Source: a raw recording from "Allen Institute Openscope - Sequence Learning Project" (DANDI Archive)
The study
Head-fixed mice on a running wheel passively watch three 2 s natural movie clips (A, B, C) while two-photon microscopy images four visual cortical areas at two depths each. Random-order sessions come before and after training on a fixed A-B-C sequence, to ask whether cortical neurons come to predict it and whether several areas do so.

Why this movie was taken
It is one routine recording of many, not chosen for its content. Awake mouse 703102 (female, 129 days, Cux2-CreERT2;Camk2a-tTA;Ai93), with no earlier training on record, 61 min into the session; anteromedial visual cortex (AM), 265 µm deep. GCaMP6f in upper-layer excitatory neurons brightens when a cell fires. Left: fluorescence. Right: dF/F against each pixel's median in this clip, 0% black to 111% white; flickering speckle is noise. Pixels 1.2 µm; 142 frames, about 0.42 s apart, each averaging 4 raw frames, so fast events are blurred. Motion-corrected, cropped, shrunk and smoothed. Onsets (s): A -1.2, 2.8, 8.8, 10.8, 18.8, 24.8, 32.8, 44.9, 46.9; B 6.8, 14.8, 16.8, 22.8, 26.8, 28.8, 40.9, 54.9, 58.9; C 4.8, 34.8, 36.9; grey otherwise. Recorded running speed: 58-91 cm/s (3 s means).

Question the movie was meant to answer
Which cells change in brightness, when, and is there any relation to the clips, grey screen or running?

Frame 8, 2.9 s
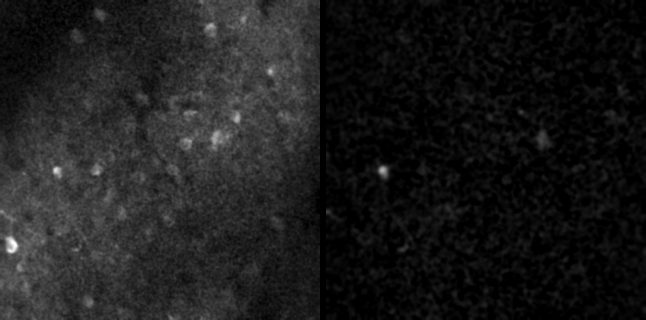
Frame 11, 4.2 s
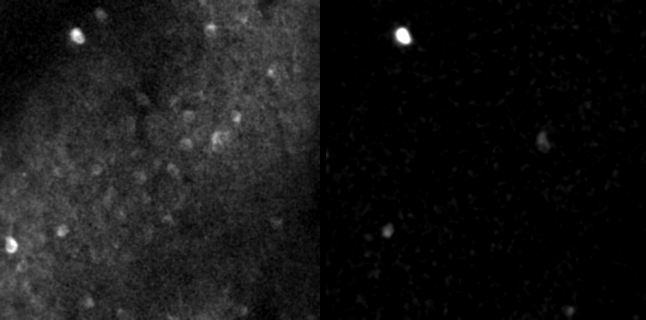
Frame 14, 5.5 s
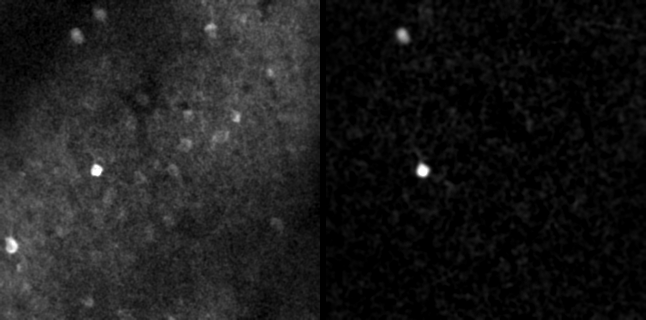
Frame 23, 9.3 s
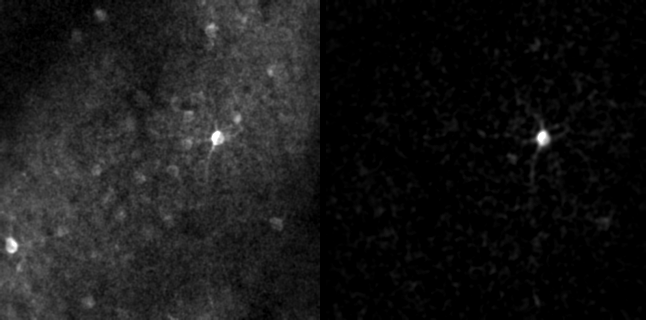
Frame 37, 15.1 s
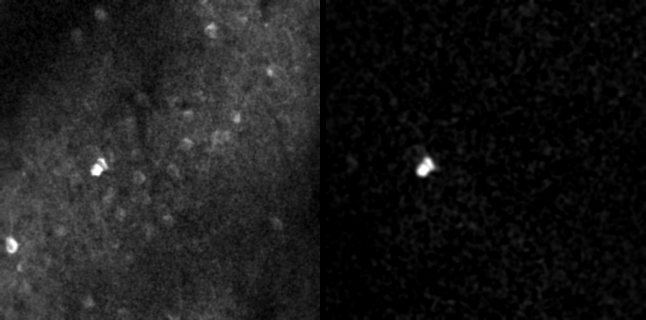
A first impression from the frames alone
The same three separated neurons are active together after two A clips, but not after A shown twice. Seen: at 1.7 s (0.9 s after A) and 21.5 s (0.7 s after A) the far-left neuron, the left-of-centre neuron and a weaker upper neuron above the A pair are all bright. At 13.5 s, after back-to-back A clips, only the left-of-centre neuron stands out clearly; at 50.5 s, after another A-A repeat, it is again the clear survivor. The notes treat the far-left cell as largely spontaneous and do not link the upper cell to the end of A. Inference: the end of A may recruit a small ensemble that adapts when A repeats. Two occurrences could be chance; what preceded the A at -1.2 s is unknown, and the far-left and upper cells also fire elsewhere (18.5 and 56.8 s).

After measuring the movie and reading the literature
Three cells together twice after clip A: chance
Three brain cells lit up close together after 2 of 2 single showings of clip A and after 0 of 2 repeated showings, but only one of them follows the end of A reliably, and across 60 active cells an overlap of this kind is not unusual.

The decisive test, three-cell coactivity at every A-to-grey change of the session, cannot be run here. There are four such changes in this minute, and the clip before the first A is hidden by the excerpt.

Seen: the far-left and upper cells are active after 2 of 2 A clips taken as single and 0 of 2 repeated ones; the centre cell after 4 of 4. The flashes are real cell bodies with calcium-like decay. "Together" is only half right. In the first event the upper cell begins before A ends and has mostly faded when the far-left cell starts; all three share a frame only in the second event, when two other cells are also bright. Averaging to 0.42 s and slow GCaMP6f decay widen such overlaps.

The centre cell answers at full strength after repeats (0.98, 0.93 against 0.92, 0.97), so the one reliable member shows no adaptation. Whether the other two adapt is untested.

Is the coincidence remarkable? Taken alone, yes: the trio's shift p is 0.004 by frames, the two sparse cells fit the split jointly in about 0.3% of independent shifts, and only 90 of 34,220 triples share as many frames. But they were chosen because they coincide. Over all 60 active cells, two or more fit this split in 20% of shuffles, and some split in 61%; keeping natural coactivity gives 21% and 72%. Of 360 triples that recur at least twice, 182 exceed chance by as much as this one. Recurring triples do exceed the shuffled median of 189, so some shared drive or state exists.

The same field 12 days later registers well. The trio does not recur at 0 of 2 A-to-grey changes, but only the centre cell is clearly visible; the far-left location gives a single-frame blip after the single A. Other movies show other fields. Newly active cells drop after repeats for A in the main movie, rise for B, and show no clear drop on the later day.

One cell leaves a modest lead: the centre cell fires after 5-6 of 7 A endings against 1 of 8 others, and later after 3 of 5 against 0 of 12, though then 0 of 2 before grey. It also fired once after B and once just after A began. Windows were chosen afterwards; this is one cell, cause unknown.

Nearest opened paper: PMC8376248, recurring layer 2/3 ensembles. Sparse movie-timed bursts are known (PMC8397750). The record reports no trio, and no project paper was found. Judgement, inferred: most likely chance overlap.

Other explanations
1. End-of-A ensemble that adapts on repetition (about 4%). For: FL and UP 2/2 versus 0/2. Against: LC, the only reliable member, is not reduced (0.98, 0.93 versus 0.92, 0.97, though near a similar ceiling, so weak); UP starts before A ends in event 1; FL is weak in event 2; chance 20-72% by null.
2. Shared state or eye/body movement bringing several cells up together (about 13%). For: excess of recurring triples, two other bright cells at 21.5 s. Untested: no pupil data, running only as 3 s means and always 58-91 cm/s.
3. Artefact of imaging or processing (about 3%). Compact somata about 48 um apart (FL-LC) with local background removed argue against invented events. But 0.42 s averaging plus GCaMP6f decay can make staggered firing look simultaneous (event 1), and the excerpt hides the clip before the first A.
4. LC alone has an A-related response (a single-cell account that fits inside the best explanation; about 65%). Main movie: 6/7 A-run ends versus 1/8 other ends, but 5/7 versus 1/8 with a smaller region or slightly higher threshold (Fisher p 0.010 becomes about 0.04, my arithmetic); circular p=0.014. Against: it also fired at 31.1 s after B and at 45.4 s just after A began. Twelve days later 3/5 versus 0/12 (Fisher p=0.015, circular p=0.007), but 0 of 2 A-to-grey changes and a longer delay. Windows were chosen post hoc; one cell only.

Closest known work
NEAREST, opened (passages): PMC8376248, recurring coactive layer 2/3 ensembles in awake mouse visual cortex, defined against circular-shift surrogates, some stable over weeks. Same: recurring coactivity, same kind of null. Differs: no end-of-clip ensemble or adaptation to a repeat in the passages read. What would be left as new, if real: loss of some members after a repeated clip; not supported here.
PMC8397750 (opened, passages): V1 neurons answer natural movies in sparse, timed episodes whose gain changes over weeks. Same: sparse timed bursts changing over days, as in LC. Differs: V1, 30 s movie.
PMC10849505 (opened, passages): grey-responsive cells and temporally specific grey-period activity in V1 sequence training. Differs: gratings, V1, no trio.
PMC11015011 (opened, passages): ensembles with activated and inactivated members. Differs: no offset or repeat effect in the passages read.
PMC8057817 (abstract only): population OFF responses, auditory cortex.
PMC8967903 (abstract only): locomotion effects across visual areas.

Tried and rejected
Not runnable: whole-session three-cell coactivity split by repetition; pupil or fine-grained running.
Tested and rejected: noise, spill-over and clipping as the source; adaptation of LC; specificity of the split across cells; a general drop of newly active cells after repeats: A-to-grey in the main movie does drop (4 and 6 versus 1 and 1), which favours the first reader, but B-B-to-grey gives 7 versus 2 and 1 for B-to-grey, and 12 days later A-A-A-to-grey gives 5 versus 7.
Day matching: image correlation 0.65, clear peak, no rotation. Soma contrast on the two days: LC 7.3 and 4.5, FL 3.8 and 0.5, UP 2.6 and 0.5, so FL and UP are effectively not seen later. FL's location shows one isolated frame (0.20) 0.5 s after the single A at 52.9 s and none after A-A-A; a one-frame blip, and the one hint there in favour of the finding.
Corrected from my first draft: two, not three, other cells are clearly bright at 21.5 s; LC's 6/7 depends on a borderline event.

